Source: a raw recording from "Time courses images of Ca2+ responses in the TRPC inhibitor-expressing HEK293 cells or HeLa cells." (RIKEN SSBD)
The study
The authors characterise 1-BP, a small-molecule inhibitor of the TRPC3/6 channels that is applied in the bath, using Fura-2 ratio imaging of cytosolic Ca2+. Other recordings use HEK293 cells transfected with TRPC channels.

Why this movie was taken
It is the vehicle (DMSO, no inhibitor) recording for an assay of store-operated Ca2+ entry. HEK293 cells (293T in the file labels) loaded with Fura-2 are given 1 µM thapsigargin, which blocks Ca2+ uptake into the endoplasmic reticulum, in Ca2+-free solution; 2 mM Ca2+ is then added back. The archive title says ATP, but the file labels and paper say thapsigargin. Addition times were not recorded; the record's estimates are about 5 min (thapsigargin) and 10 min (Ca2+). Both panels show the same field. Left, grey: mean fluorescence of the two excitation channels. Right: their ratio (inferred 340/380 nm), log scale, blue (low Ca2+, 0.48) through cyan, green and yellow to red (high, 4.13); brightness follows dye fluorescence. 241 frames, 5 s apart, 0 to 20 min; pixel size unknown. The ratio is uncalibrated, from 8-bit exports, background-subtracted and lightly smoothed; contrast is fixed.

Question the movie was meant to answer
Does cytosolic Ca2+ change during each phase of the protocol and, if so, when, how much, and how uniformly across cells?

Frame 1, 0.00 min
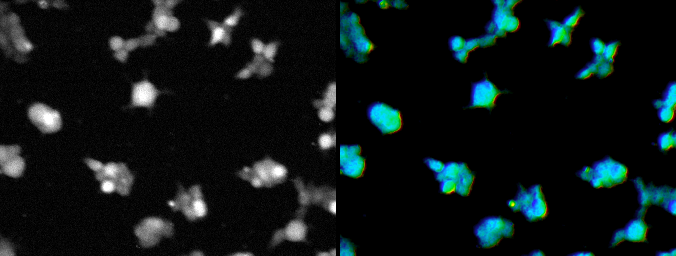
These HEK293 cells hold cytosolic Ca2+ far below the level outside the cell or in the endoplasmic reticulum (ER), because pumps keep removing it: SERCA into the ER, and the plasma-membrane pump, helped by exchangers, out of the cell. SERCA uptake balances a constant passive leak from the ER. Thapsigargin will block SERCA, so the leak should empty the store into the cytosol. In other work, the ER sensor STIM1 detects that loss, clusters at ER–plasma membrane junctions and opens Orai1 channels; without external Ca2+ these have almost nothing to carry, so restoring Ca2+ tests entry separately from release. This vehicle run sets the reference for whether 1-BP affects that pathway as well as TRPC3/6.

The cells are now at rest, with stores presumably filled. Single cells and small clumps nearly all show a low Fura-2 ratio, and brightly and dimly loaded cells read alike, as expected when the ratio cancels dye amount. A few small, rounded cells or fragments at clump edges read higher, perhaps because they are stressed and handle Ca2+ poorly. The low rim on one side of each cell and high rim on the other repeats in the same direction everywhere, so it is channel misalignment, not a Ca2+ gradient beneath the membrane.

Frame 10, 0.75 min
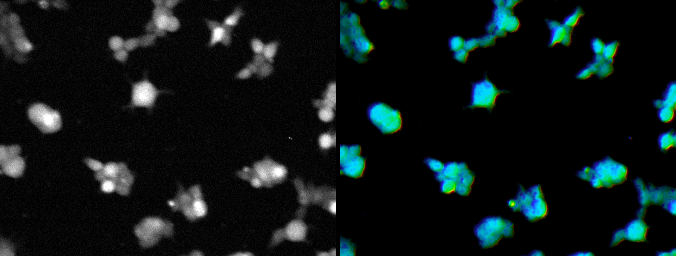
The HEK293 cells stay at rest: leak and pumping of cytosolic Ca2+ remain balanced, and over these 45 s no cell or clump shows a ratio change larger than frame-to-frame flicker. At one frame every 5 s, a typical store-release spike, which lasts tens of seconds in other work, should have been caught. These cells are therefore probably not oscillating spontaneously, and touching neighbours pass no Ca2+ wave through the clumps. That gives a flat baseline against which a later rise can be timed.

The few small, rounded cells at clump edges keep their higher ratio, so theirs is a sustained offset rather than a passing transient. Poor Ca2+ extrusion in stressed cells would fit, but so would dye trapped in organelles or incompletely processed dye; their response to thapsigargin may help separate these. The steady baseline cannot show whether external Ca2+ has already been removed, because resting cells can hold a similar level either way for this long.

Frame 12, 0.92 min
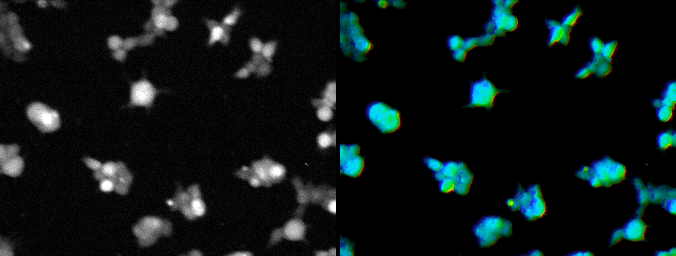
The HEK293 cells remain at rest, with Ca2+ leak and removal still in balance. Over these 10 s the Fura-2 ratio inside the cell bodies stays low, with only slight flicker in isolated cells and clumps alike, and the small high-ratio cells at clump edges keep their offset. Nothing yet suggests that SERCA has been blocked: thapsigargin should let the ER leak raise the ratio in most cells over tens of seconds to minutes, not merely alter their edges.

All the cells shift together by a small amount, so this is movement of the field, not migration or contraction. Slight changes in the high-ratio rims, as on the branched cells, probably come from that shift between the two excitation exposures rather than from Ca2+ entry beneath the membrane. Cell interiors are therefore the safer place to look for the first response.

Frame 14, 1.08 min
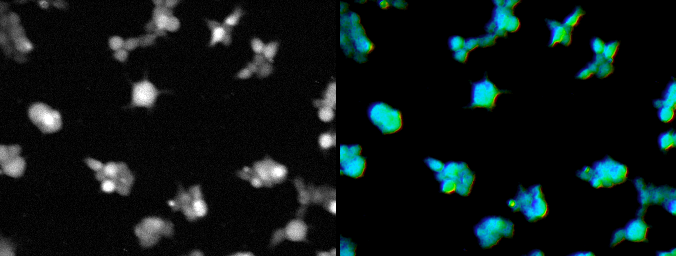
The HEK293 cells are still at rest, with Ca2+ leak and removal in balance. Over these 10 s the Fura-2 ratio stays low in the cell interiors, in the solitary spread cell as well as in the compact clumps, and no cell departs from its neighbours by more than flicker. The stores are therefore probably still filled, with SERCA still working, although a block begun only seconds ago would not yet show.

The whole field slips slightly again, all cells together, perhaps from stage drift or flow in the bath. The faint slope in ratio across the spread cell and the oval clump runs the same way as their mismatched rims and does not steepen. It is better explained by channel offset than by Ca2+ entering on one side, since free Ca2+ would normally even out across a cell this small within seconds.

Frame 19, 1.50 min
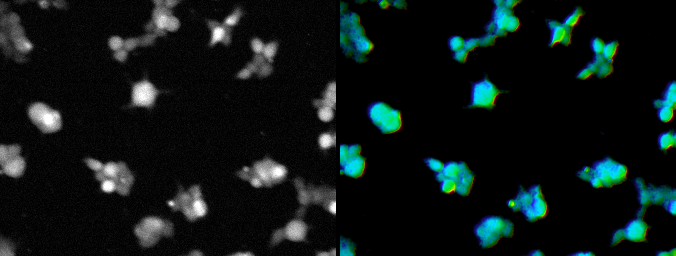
Most HEK293 cells are still at rest, but a few are starting to gain cytosolic Ca2+ on their own. In the two branched cells the Fura-2 ratio inside the cell bodies has climbed since 1.17 min, from about 0.9 to 1.0-1.15, and in the bright, rounded cell of the clump left of centre it has crept from 0.9 at the start to 1.1. The oval clump and the solitary spread cell are only slightly higher than at 1.08 min, and most other clumps stay at their low ratio.

A SERCA block reaching the whole bath should give a climb that spreads to most cells, so thapsigargin is an unlikely cause. Spontaneous IP3-driven release, or a response to the disturbance that made the field slip between about 0.8 and 1.5 min, could act on a few cells only. The slope across the spread cell still follows its mismatched rims and gives no good evidence of local Ca2+ entry; in the branched cells it is the interior that has risen, and only continuation will separate a response from noise.

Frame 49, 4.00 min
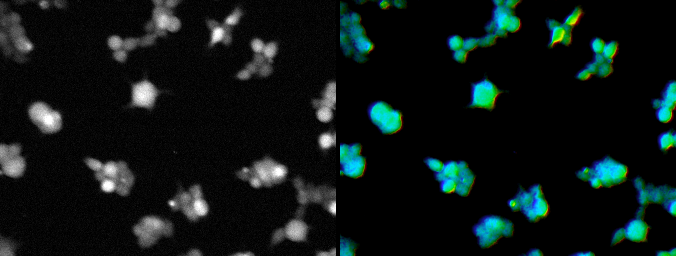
A few HEK293 cells raise their cytosolic Ca2+ slowly and spontaneously, while most keep the resting balance. The two branched cells roughly double their Fura-2 ratio, to about 1.6-1.8 near 2.8 min, and still read about 1.4-1.6 at 4.00 min. The inferred 340 nm signal brightens as the 380 nm signal dims, inside the cell bodies, so this is a Ca2+ rise and not only misaligned edges. The clump beside them rises less, to about 1.1. The bright, rounded cell in the clump left of centre peaks near 1.15 at about 2 min, then falls to 0.8, below where it started.

These rises last minutes, pass no visible wave to touching neighbours and spare most cells, unlike a SERCA block. Release through IP3 receptors or extra Ca2+ entry could cause them, perhaps prompted by the handling that moved the field around 0.8-1.5 min; the ratio cannot say which. If Ca2+ came from the ER and was then exported, those stores would be partly spent. The oval clump holds steady and the spread cell drifts up by about 0.1, so thapsigargin has probably not yet acted on the population.

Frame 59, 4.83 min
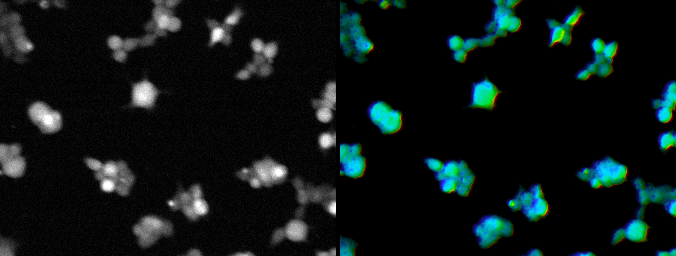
The few HEK293 cells that raised their Ca2+ now export it, while the rest remain at rest up to the estimated time of thapsigargin addition. The branched cells' Fura-2 ratio falls from about 1.4-1.6 to 1.15-1.2, and the bright, rounded cell in the clump left of centre sinks to about 0.75, like its neighbours. Elsewhere no rise persists: spread cells, compact clumps and the dim chain stay within flicker of their level at 4.00 min.

A SERCA block in place for most of this interval would probably have begun to show as a rise shared by most cells, so the stores of most cells are probably still loaded; drug that arrived only in the last few seconds cannot be excluded. The cells that have just had a transient may hold less releasable Ca2+ than their neighbours. Most cells thus give a nearly level baseline, slightly above where they began, but the branched cells are still recovering, so their baseline is not flat. The tiny drop in some clump interiors is too little to show that Ca2+ has been removed from the bath.

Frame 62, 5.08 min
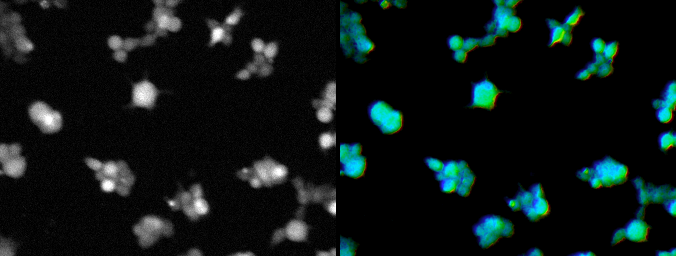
The HEK293 cells have not visibly begun releasing stored Ca2+, although the protocol has reached the estimated time of thapsigargin addition. Over these 15 s the Fura-2 ratio stays low in the spread cell, the compact clumps and the dim chain. The large clump at right dips slightly and then returns, with no net climb, so this is flicker rather than a response.

A silent start does not show that the drug is absent. Thapsigargin must mix through the bath, cross the plasma membrane and bind SERCA. Even then, cytosolic Ca2+ rises only as fast as the ER leak outruns extrusion by the plasma-membrane pump and buffering in the cytosol. In other work, that takes tens of seconds to a few minutes, unlike the abrupt spike when an agonist opens IP3 receptors. A gradual climb shared by most cells would therefore be the expected sign of SERCA block.

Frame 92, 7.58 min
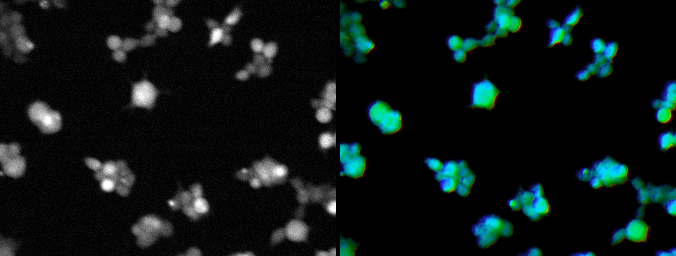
The HEK293 cells have now released stored Ca2+ into the cytosol and removed most of it again. The Fura-2 ratio begins to rise about 5.2 min, goes from about 0.83 to 1.3 in the typical cell by 5.8-5.9 min, then declines more slowly to about 0.86 at 7.58 min. Most cells reach half their rise within about 15 s of each other with no direction across the field, so no wave passes between them. This modest, near-synchronous transient fits SERCA block reaching the whole bath. An agonist such as ATP would usually spike faster, but timing alone cannot exclude it.

With SERCA blocked, the plasma-membrane pump probably does most of the clearing as the ER leak wanes. The lack of a high plateau fits Ca2+-free solution, where open Orai1 would carry little.

Cells differ. The dim clump at upper left rises most, about 2.5-fold, and the large round cell at lower right is still elevated. The branched cells, the clump beside them and the bright rounded cell left of centre rise least; these are the cells whose Ca2+ went up by itself in the first minutes, so their stores were probably already partly spent.

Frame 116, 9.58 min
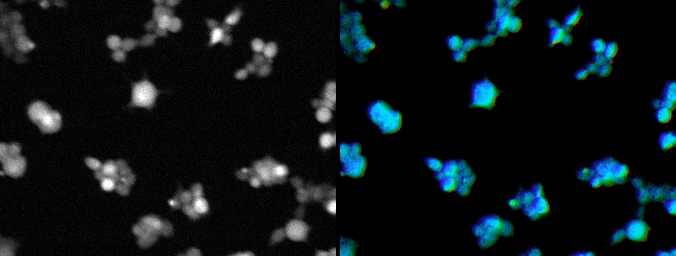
The HEK293 cells finish clearing the Ca2+ released from their stores and go below where they started, extrusion having outpaced what remains of the ER leak. The Fura-2 ratio falls smoothly in nearly all cells, mostly before about 8.9 min, from about 0.86 to 0.71 in the typical cell, against about 0.83 just before release. The oval clump, still above its baseline at 7.58 min, falls clearly too. The large round cell at lower right also declines, but later, so its removal is probably slower or its leak longer-lasting. A plasma-membrane pump still activated by the earlier rise, or the loss of background entry in Ca2+-free solution, could produce such an undershoot.

Low cytosolic Ca2+ does not mean refilled stores. If SERCA is blocked, Ca2+ leaves across the plasma membrane and the ER stays depleted; STIM1 and Orai1 are then probably already engaged but have little external Ca2+ to carry. An agonist transient followed by recovery could end at a similarly low ratio. No second rise has begun, so Ca2+ add-back is not yet evident, and the low, nearly level ratio gives a good reference for entry.

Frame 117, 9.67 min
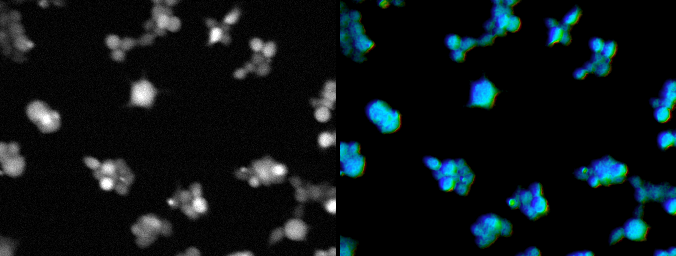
The HEK293 cells stay in their low-Ca2+ state, with extrusion about matching what is left of the ER leak, and store-operated entry is not yet visible. Over these 5 s the Fura-2 ratio inside the solitary spread cell, the oval clump, the dim chain and the large round cell at lower right changes by no more than flicker. The small high-ratio spot at the edge of the right-hand clump also keeps its offset.

All the cells jump together by a small step, so the field has moved and the cells have not migrated. Fluid being added for the Ca2+ step could nudge the dish in this way, but similar slips occurred during the quiet baseline, so the jump does not date the addition. If Orai1 is already open, restored Ca2+ should raise the ratio within seconds to tens of seconds in most cell interiors. Slightly altered rims, as seen here, are better explained by the shift between exposures.

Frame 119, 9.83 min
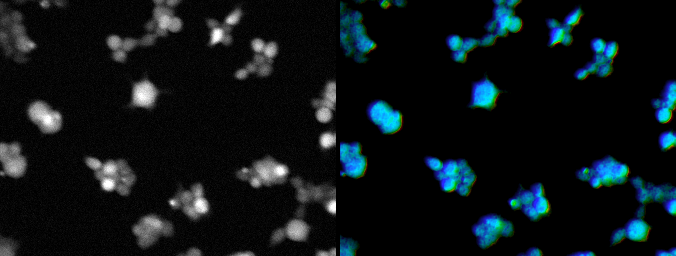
The HEK293 cells remain in the low-Ca2+ state that followed store release, and neither Ca2+ entry nor further clearance is visible over these 10 s. The Fura-2 ratio inside the solitary spread cell, the oval clump, the right-hand clump and the large round cell below it changes by no more than flicker. In the dim chain, small patches shift slightly, but its dye signal is weak and the patches do not spread, so noise is likelier than local Ca2+ release.

This steadiness suggests that extrusion still balances the residual leak from the ER, with little Ca2+ crossing the plasma membrane. Orai1 may already be open with almost no external Ca2+ to carry, but a low ratio cannot tell open channels from closed ones; only the add-back can. All the cells slip together again without a ratio rise, so the movement still does not mark the addition.

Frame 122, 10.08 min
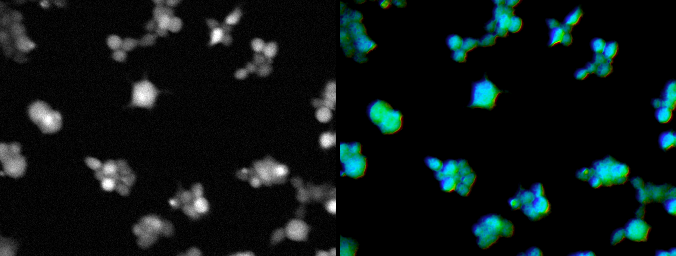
Ca2+ has begun to enter the HEK293 cells, most likely because external Ca2+ has returned while store-operated channels were already open. The Fura-2 ratio stays flat to 10.00 min, then climbs within a single 5 s step in most cell interiors, from about 0.71 to 0.83 in the typical cell: clearly in the oval clump, and also in the dim chain, the clump at the left edge and the large round cell at lower right. The rise exceeds earlier flicker and fills cell bodies, so field movement cannot readily explain it.

This onset is sharper than the release phase, as expected if STIM1 had already engaged Orai1 and only the ion was missing. One frame cannot exclude other entry routes, and persistence is still to be shown.

Cells already differ: the oval clump leads, while the branched cells and bright round cells at the right edge change little. Uneven arrival of Ca2+ or differences in Orai1 activity could contribute.

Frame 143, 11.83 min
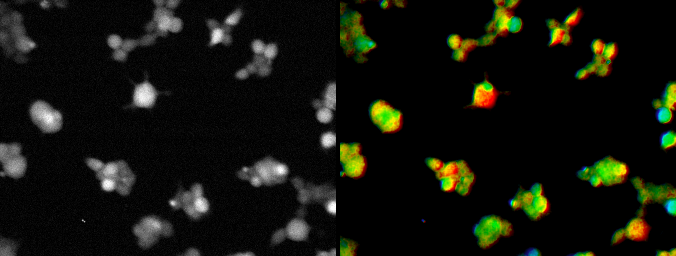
Ca2+ entry into the HEK293 cells now far outpaces extrusion, then extrusion begins to catch up. The Fura-2 ratio rises about fourfold in the typical cell, from 0.7 to 2.8, climbing steeply by 10.33 min and highest around 10.7-11.0 min, then eases to about 2.2 at 11.83 min. This rise, larger than the release transient, confirms the 10.08 min onset and strongly supports store-operated entry, probably through Orai1, though a no-thapsigargin control would be needed to exclude other routes.

With SERCA probably blocked, store refilling is unlikely to explain the decline; slow Ca2+-dependent Orai1 inactivation, in which calmodulin loosens STIM1 from Orai1 [PMC5648805], and a stimulated plasma-membrane pump are likelier. The oval clump falls from about 10.7 min, while the spread cell holds its peak to about 11.25 min, partly at the scale limit. The branched cells respond strongly, so their weak start was a lag.

A few rounded cells hardly take part. The upper one at the right edge and the one on the upper chain stay below 1.0 while touching neighbours peak, then creep to about 1.0-1.1. Both released their stores normally, reaching 1.4, so lack of release does not explain it; store-operated entry itself is probably weak. In other cells it is suppressed in M phase [PMC4768259], so they may be dividing, but no nucleus or chromosome is visible.

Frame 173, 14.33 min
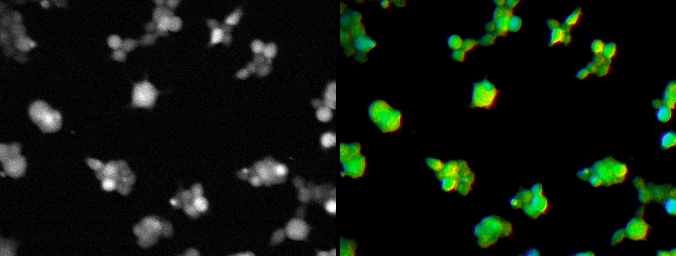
The HEK293 cells now settle towards a lower but still elevated Ca2+ plateau, as extrusion catches up with continuing entry. The Fura-2 ratio falls in most cell interiors, from about 2.2 to 1.5 in the typical cell, fastest up to about 13.1 min, and remains about twice its pre-entry level at 14.33 min. Dye fluorescence stays nearly steady, so the fall does not reflect cells losing dye. With SERCA probably blocked, a sustained plateau fits depleted stores that keep Orai1 partly active. Ca2+-dependent channel inactivation and faster plasma-membrane pumping could both lower it, and this recording cannot separate them.

The responding cells become more alike: the solitary spread cell and the large round cell at lower right fall furthest from their high peaks, while the oval clump, already declining, falls less. The large round cell's prompt fall weakens my earlier suggestion that its Ca2+ removal is slow.

The poorly responding rounded cells run on a different clock. The one on the upper chain peaks at only about 1.2 near 12.4 min and the upper one at the right edge at about 1.1 near 13.3 min, two minutes or more after their neighbours. Entry in them is therefore slow as well as small, as if few channels open or few STIM1-Orai1 contacts have formed.

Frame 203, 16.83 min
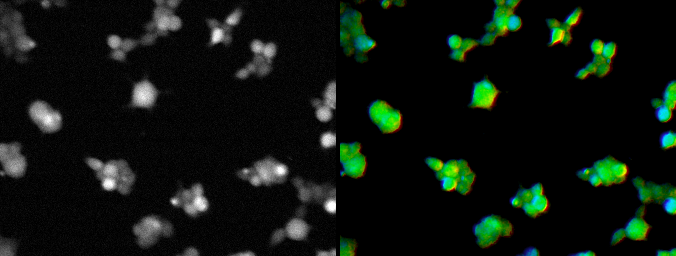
Most HEK293 cells hold a raised cytosolic Ca2+ level that sinks only slowly, so entry through store-operated channels is now almost matched by extrusion. Over these 2.5 min the typical Fura-2 ratio drifts from about 1.5 to 1.4, without steps, spikes or waves, and most interiors stay well above their pre-entry level. The plateau noted at 14.33 min is therefore a gentle slope rather than a flat line.

Cells that were still higher fall most: the solitary spread cell, and the upper cell and bright rounded cell in the clump left of centre. The oval clump and the clumps below centre change less. Relative differences among the responding cells stay about the same, so they have stopped converging. The poorly responding rounded cells at the right edge and on the upper chain fall from about 1.0 to 0.8-0.9, back to or near their pre-entry level; their little entry has almost been cancelled by extrusion.

Thapsigargin blocks SERCA irreversibly in other work [PMC10758431], so lasting store depletion would keep Orai1 partly open and explain why Ca2+ has not returned to rest in most cells. Slow channel inactivation or a gradually more active plasma-membrane pump probably causes the drift. Dye fluorescence stays nearly constant, making dye loss an unlikely cause.

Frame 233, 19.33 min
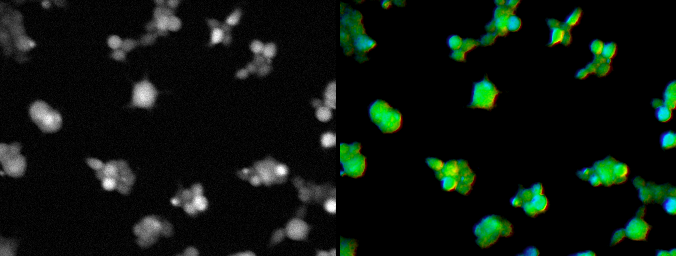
Most HEK293 cells keep their cytosolic Ca2+ raised, with extrusion only slightly ahead of continuing entry. The Fura-2 ratio slides a little further over these 2.5 min, most clearly in the solitary spread cell and slightly in the oval clump, the right-hand clump and the large round cell below it. No spike or wave appears more than nine minutes after entry began, and most cells still read nearly twice their pre-entry level. That persistence fits stores that cannot refill and so keep Orai1 partly open, though continued entry is inferred: Mn2+ quench or removing Ca2+ again would test it.

The cells have not become alike. In the clump left of centre the bright upper cell still reads among the highest, perhaps from stronger entry or weaker extrusion. The rounded cells at the right edge and on the upper chain stay at about 0.8, their level before thapsigargin or lower. Their stores should be as empty as their neighbours', so this is better read as little entry than as refilled stores.

This vehicle run thus gives a modest release transient, then larger, sustained entry in most cells, against which 1-BP can be compared.

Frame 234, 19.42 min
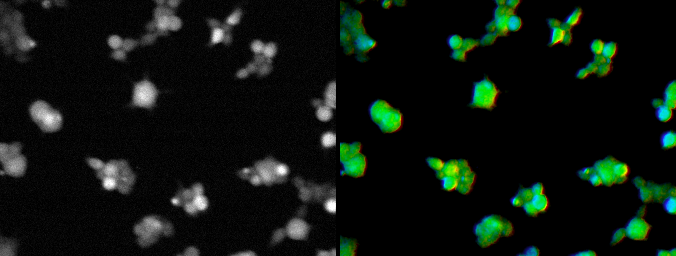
The HEK293 cells keep their raised Ca2+ plateau, with entry and extrusion so nearly matched that 5 s is too short to show the slow decline. The Fura-2 ratio inside the oval clump, the solitary spread cell and the clump at the left edge changes by no more than flicker, and no cell spikes. All the cells slip together slightly, so the altered rims reflect field movement rather than new entry beneath the membrane.

Differences within the clump left of centre persist across both frames: its bright upper cell reads highest, about 1.7, the cells on its right side about 1.4-1.6, and the elongated cell at its tip and the bright round cell lowest, about 1.25 and 1.1. Touching neighbours evidently need not share one Ca2+ level; each probably sets its own balance of Orai1 entry and plasma-membrane pumping, although overlapping cells could blur the values. The same holds on the upper chain, where a rounded cell near its pre-entry level sits against neighbours that stay high.

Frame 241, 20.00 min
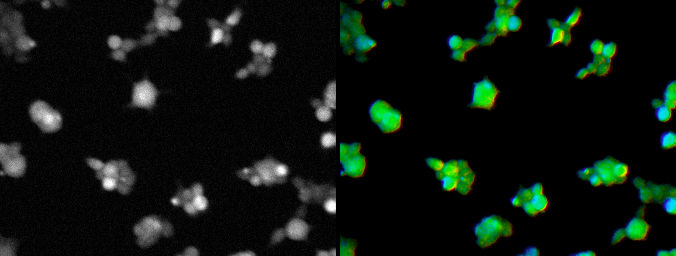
Most HEK293 cells end the recording with cytosolic Ca2+ still raised, with entry and extrusion almost in balance. Over these 35 s the Fura-2 ratio inside the oval clump and the solitary spread cell is at most marginally lower, hardly more than flicker, and no cell spikes. In the clump left of centre, the bright upper cell stays slightly above the right-hand cells, so that small difference is stable rather than a passing oscillation. The rounded cells at the right edge and on the upper chain remain near 0.8, with no sign of a plateau.

Nearly ten minutes of raised Ca2+ fits SERCA staying blocked, stores staying empty and Orai1 staying partly open. The movie ends before most cells recover, so it cannot show how long entry would last.

For the question asked, both phases raise Ca2+: a modest, transient release of about 1.6-fold in the typical cell, then about a fourfold rise after add-back that settles near 1.8-fold. Most cells respond nearly together but differ in size and decay; a few that had an early spontaneous rise release little, and a few rounded cells release normally yet admit little Ca2+. Peak height is underestimated in cells that reach the scale limit.

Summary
Resting HEK293 cells keep cytosolic Ca2+ low by balancing ER leak against SERCA uptake and export across the plasma membrane. Most stay nearly level up to 5.1 min, drifting up slightly. A few do not: the two branched cells double their ratio by about 2.8 min and then recover, with smaller rises in the clump beside them and in the bright round cell left of centre.

From about 5.2 min most cells release Ca2+ together, peaking near 5.9 min at about 1.6 times baseline, as expected when SERCA is blocked and leak goes unopposed. Export then clears the cytosol by about 9.6 min, to below the starting level. Emptied stores have probably engaged STIM1 and Orai1, with little external Ca2+ to carry.

After 10.00 min Ca2+ enters abruptly, fitting add-back. The typical ratio rises about fourfold by 10.7-11.0 min, falls quickly until about 13.1 min, then declines slowly. Most cells are still about 1.8 times their pre-entry level at 20.00 min, so entry and export are nearly balanced. A few rounded cells respond late and weakly and return to near their pre-entry level.

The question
The movie answers clearly that Ca2+ rises in both phases, and when. Release is modest and transient (about 5.2 to 9.6 min); the rise after add-back starts by 10.08 min and is larger and sustained. The 9.58, 10.83 and 20.00 min frames show the low level before entry, the peak and its persistence.

On uniformity, timing is shared by most cells, with release reaching half its height within about 15 s across the field and no wave. Size is not: release ranges from almost none to about 2.5-fold, and entry from under 1.5-fold to over 5-fold, with no clear link between the two. The ratio is uncalibrated, the highest peaks reach the scale limit, and rims are misaligned. The mechanism is inferred: addition times are estimates, and no control without thapsigargin or with Orai1 blocked is shown. The inhibitor's effect cannot be judged from this run.

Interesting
1. Release without entry: the upper round cell at the right edge and the one on the upper chain release Ca2+ to a ratio of 1.4, like or above their neighbours, but after add-back reach only about 1.1-1.2, two minutes or more late, then fall to about 0.8. Store-operated entry is suppressed in M phase in other cells [PMC4768259], so these may be dividing; unhealthy cells with little STIM1 or Orai1 would also fit. Sure of the weak entry, which clipping does not explain; the cause is a guess. Test with a DNA stain, STIM1 and Orai1 imaging, and Mn2+ quench.

2. Early rise, small release: cells whose Ca2+ rose by itself before 5 min release least, yet the branched cells show strong entry later. Their stores were probably partly spent beforehand and empty by add-back. Sure of the pattern; store content was not measured, and a baseline still falling may exaggerate it. Test with an ER Ca2+ sensor and logged solution changes, since the rises began about when the field first slipped.

3. Ca2+ undershoot: the typical ratio is about 0.71 at 9.58 min, against 0.77 at the start and 0.83 just before release. Export left activated by release, or lost background influx in Ca2+-free solution, could explain it. Fairly sure of the drop, since the two channels move in opposite directions from before release, but unsure of its cause. Test with calibrated ratios, vehicle without thapsigargin, and plasma-membrane pump knockdown.

